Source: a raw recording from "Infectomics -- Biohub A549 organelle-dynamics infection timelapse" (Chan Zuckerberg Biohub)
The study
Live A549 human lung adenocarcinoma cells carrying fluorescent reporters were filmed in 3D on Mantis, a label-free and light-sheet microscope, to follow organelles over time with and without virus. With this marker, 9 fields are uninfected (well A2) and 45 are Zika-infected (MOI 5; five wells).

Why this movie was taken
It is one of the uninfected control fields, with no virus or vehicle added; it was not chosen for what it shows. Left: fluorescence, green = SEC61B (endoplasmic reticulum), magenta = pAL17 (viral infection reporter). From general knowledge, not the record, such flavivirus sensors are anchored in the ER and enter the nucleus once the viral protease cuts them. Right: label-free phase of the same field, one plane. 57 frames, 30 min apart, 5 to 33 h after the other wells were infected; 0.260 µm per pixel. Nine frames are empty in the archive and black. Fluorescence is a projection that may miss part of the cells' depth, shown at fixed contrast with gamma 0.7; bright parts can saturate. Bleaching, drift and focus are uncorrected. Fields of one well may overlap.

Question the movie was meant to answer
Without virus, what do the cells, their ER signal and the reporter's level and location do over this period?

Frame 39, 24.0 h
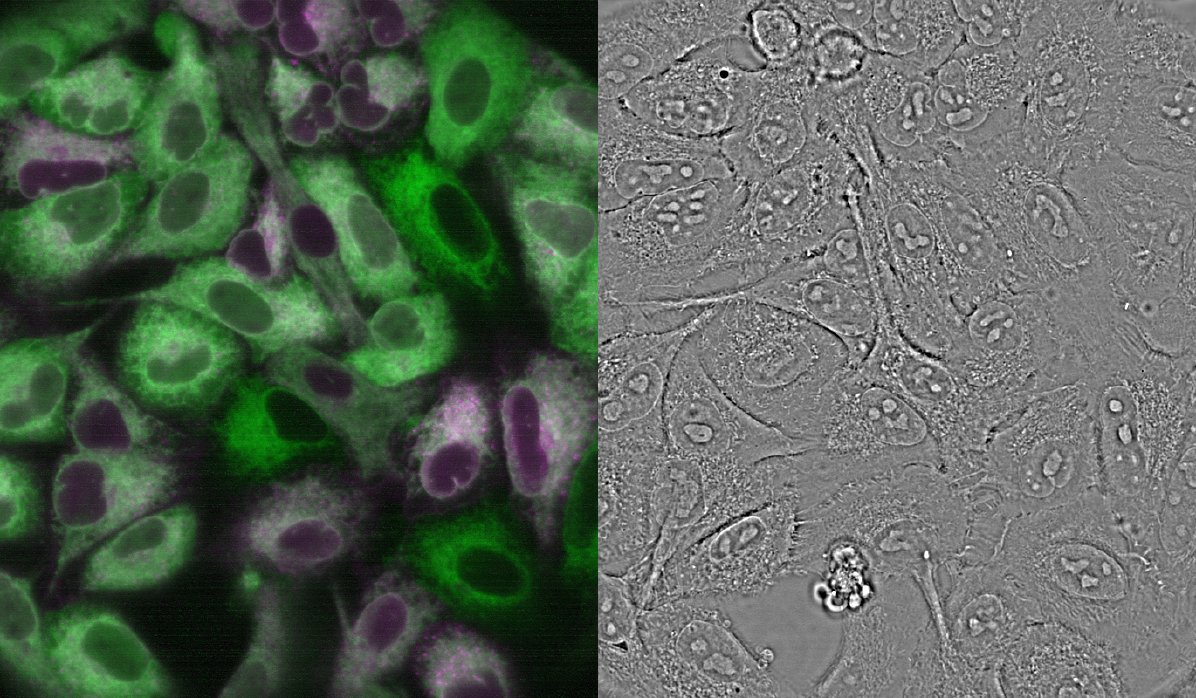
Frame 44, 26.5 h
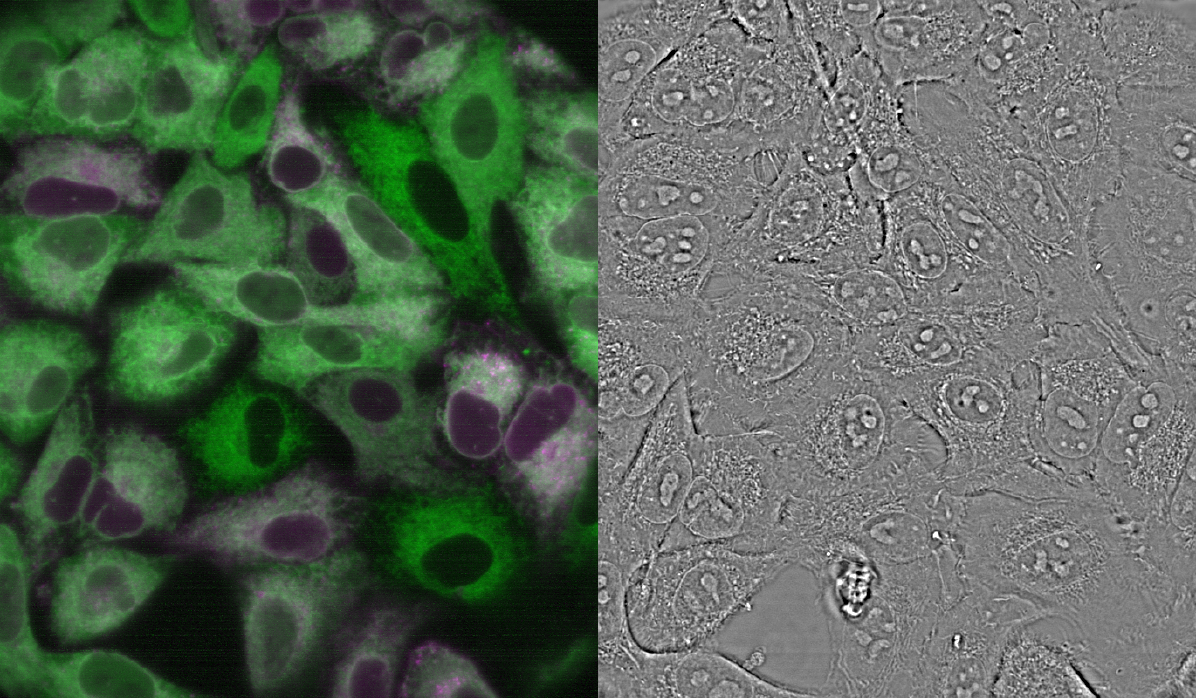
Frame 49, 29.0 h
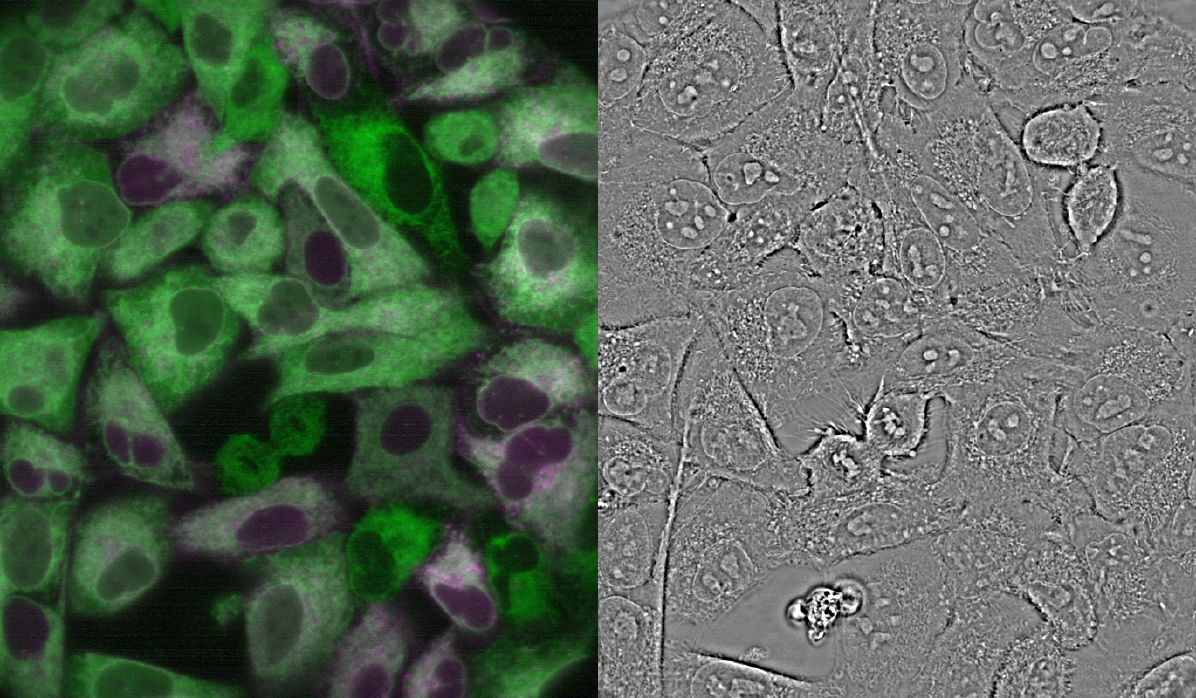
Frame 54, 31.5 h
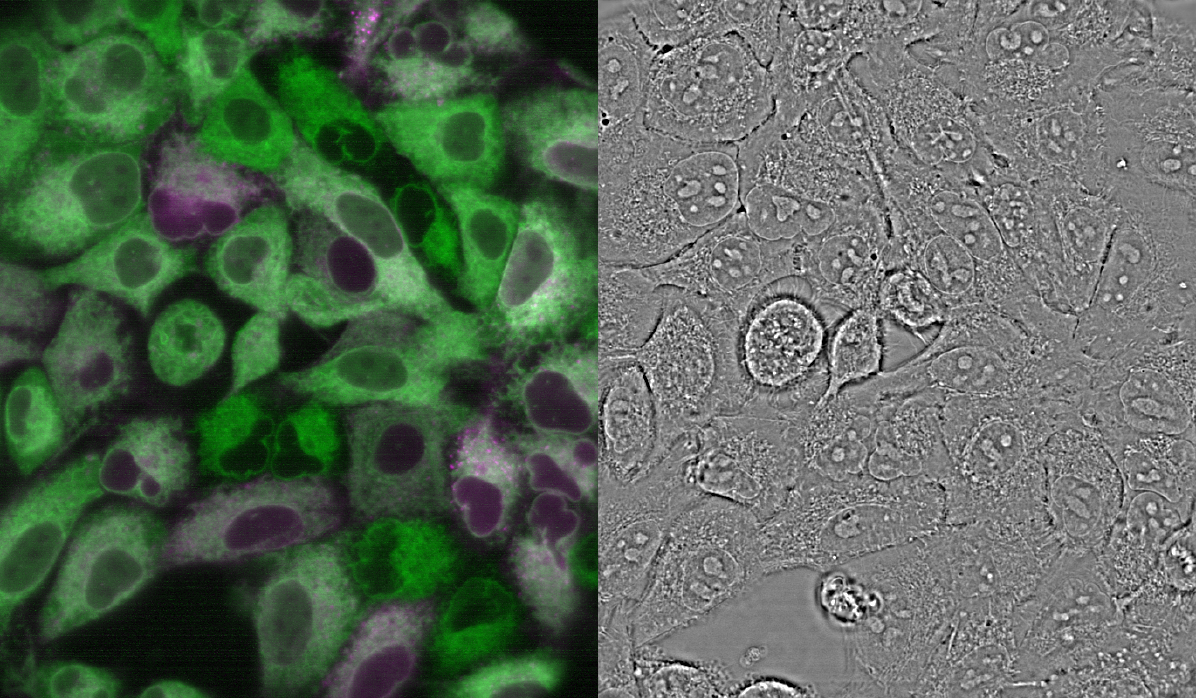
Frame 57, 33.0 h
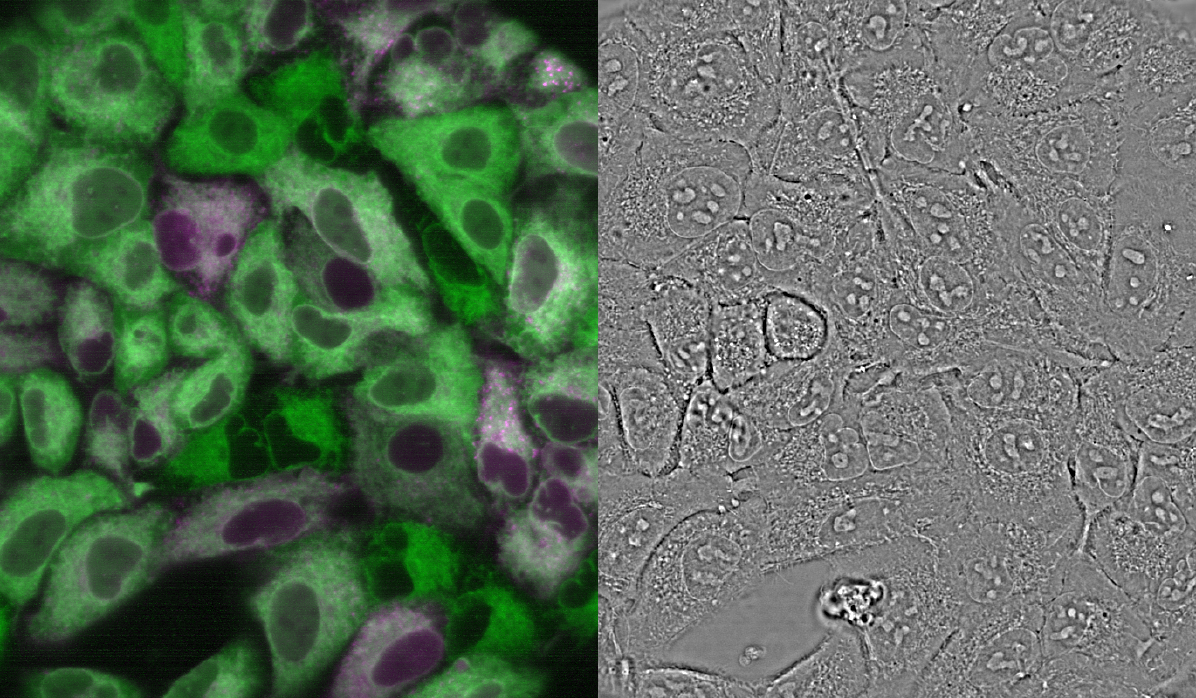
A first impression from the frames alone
Low-sensor cells often divide with ER meshed into the chromosome zone, then keep partitioned nuclei for hours. The central cell stays flat at 28.5 h while SEC61B meshes around irregular chromosomes. From 29.5 h its daughters show several dark compartments separated by SEC61B lines, still present at 33.0 h. The elongated upper cell draws in without full rounding at 30.5 h, and from 31.5 h its daughters contain SEC61B threads and bright points inside the nuclear area. The earlier low-sensor division at 6.5-7.5 h looked similar. Other cells in the same field round into spheres and some regain oval nuclei. One possibility is that poor rounding leaves membrane among the chromosomes, so the envelope seals around separate clumps; a link between ER-covered chromosomes and micronuclei is known from other work. These cells also have the cleanest SEC61B contrast, which may simply make folds easier to see.

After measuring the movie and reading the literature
Nuclei often look lobed after A549 divisions
In uninfected lung cancer cells, daughter nuclei measured after division were lobed at least once in 11 of 16 cell families, including cells with high and with low reporter, so the first reader's link to low reporter is not shown and the cause is untested.

The decisive tests, a DNA and lamin marker and a blind score of rounding and ER invasion, cannot be run here, so the cause stays open.

What is seen: the central cell has SEC61B threads among chromosome-shaped gaps at 28.5 h, and its daughters stay lobed to the end, 4 h later. The elongated upper cell divides without full rounding and has threads within its daughters' nuclear areas. The lower-right cell and the early division give irregular daughters too.

The grouping is weaker. In sixteen lineages of the main field, 11 had at least one accepted outline with solidity below 0.90: 4 of 4 low-reporter, 3 of 5 high-reporter and 4 of 7 intermediate. Reporter ratio did not predict solidity (rho 0.16, p=0.56). Low-reporter cells do have the lowest mean, but two of the four appear to be daughters of a third, followed by eye, leaving at most two families. Their nuclei were smooth before dividing again about 21.5 h later, so lobing there was not permanent. Smoothing was followed in four lineages; five were still lobed when last followed, 1.5 to 4 h after division.

The rounding idea is neither shown nor excluded. Against it, a fully rounded cell in fov0 gave a daughter crossed by a SEC61B line that smoothed in 2-3 h, a sphere in the main field gave notched daughters, and a flat, ER-meshed cell gave nuclei that were smooth after about 2 h. For it, by eye and not blind, 8 of 8 flat or angular mitoses had a lobed daughter, against 2 of 5 rounded ones. Mitosis is sampled only every 30 min.

Imaging could have added to this. A projection can draw ER lying above or below a nucleus as a line through it, focus drifts, and dark nuclei show rims better than hazy ones. In K and J the single-plane phase images show matching lobes, so those are not only fluorescence effects. One fov4 nucleus seemed to partition 2.5 h after division, but it was already irregular and one frame is blurred.

The plainest reading is that folded nuclei are common after division in these A549 cells, in cells with and without reporter. ER around misaligned chromosomes leading to micronuclei is known with the same marker (PMC9066052), and misshapen nuclei after retained membrane, pole defects or microtubule defects are known in induced settings. What is left is the spontaneous course in one uninfected well.

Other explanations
1) Poor rounding or ER among chromosomes makes the envelope seal around clumps (about 30%). For: flat 8/8 against rounded 2/5 by eye, not blind; meshed cells O and fov4. Against: E and fov0 rounded yet lobed; I meshed yet soon smooth. Not tested properly: 30-min sampling misses many metaphases (F, J and others unsampled).
2) Contrast or projection: darker nuclei show folds better (likely contributes, about 50%). For: the hazy intermediate class has the highest solidity (0.927). Against: lobes are resolved in hazy fov0 and E, and smooth rims in hazy M.
3) Clonal trait (about 25%): N and O appear to be sisters from A. Against: their nuclei were smooth in between.
4) True micronuclei or multinucleation: small separate compartments in K frame 34 and fov4 frames 52-57; undecidable without DNA.

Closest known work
Nearest opened: PMC9066052 (passages): Sec61β-labelled ER ensheaths misaligned chromosomes, delays mitosis and raises missegregation and micronuclei in RPE-1, HeLa and DLD-1. Same marker and ER-chromosome contact; it has a DNA marker, the passages read concern single misaligned chromosomes, not lobing over hours. 
PMC7773337 (opened, a check, passages): LAP1 excess leaves membrane on mitotic chromatin and gives misshapen post-mitotic nuclei; induced.
PMC12669695 (opened, a check, passages): Aurora A inhibition bends chromosome sets around poles and alters nuclear solidity; induced.
PMC4350100 (opened, a check, passages): YB-1 knockdown gives lobulated nuclei via microtubules; induced in HeLa.
PMC13761373 (abstract only): nuclear blebs typically form within 12 h after mitosis; blebs, not folds.
PMC7423972 (abstract only): limited rounding harms spindle assembly and division.
Left as new: only the spontaneous course in uninfected A549 cells.

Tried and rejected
Low-sensor specificity: no relation found in 16 lineages, weak test. Poor rounding as necessary: counterexamples E and fov0. ER meshing as sufficient for lasting lobes: counterexample I. Permanence: counterexample A to N and O, followed by eye. Not rejected: a graded effect of rounding or ER meshing. Dropped from my first version: 'usually transient' and 'late partition argues against mitotic sealing', because 5 lineages were still lobed when last followed and the late case is one irregular nucleus.

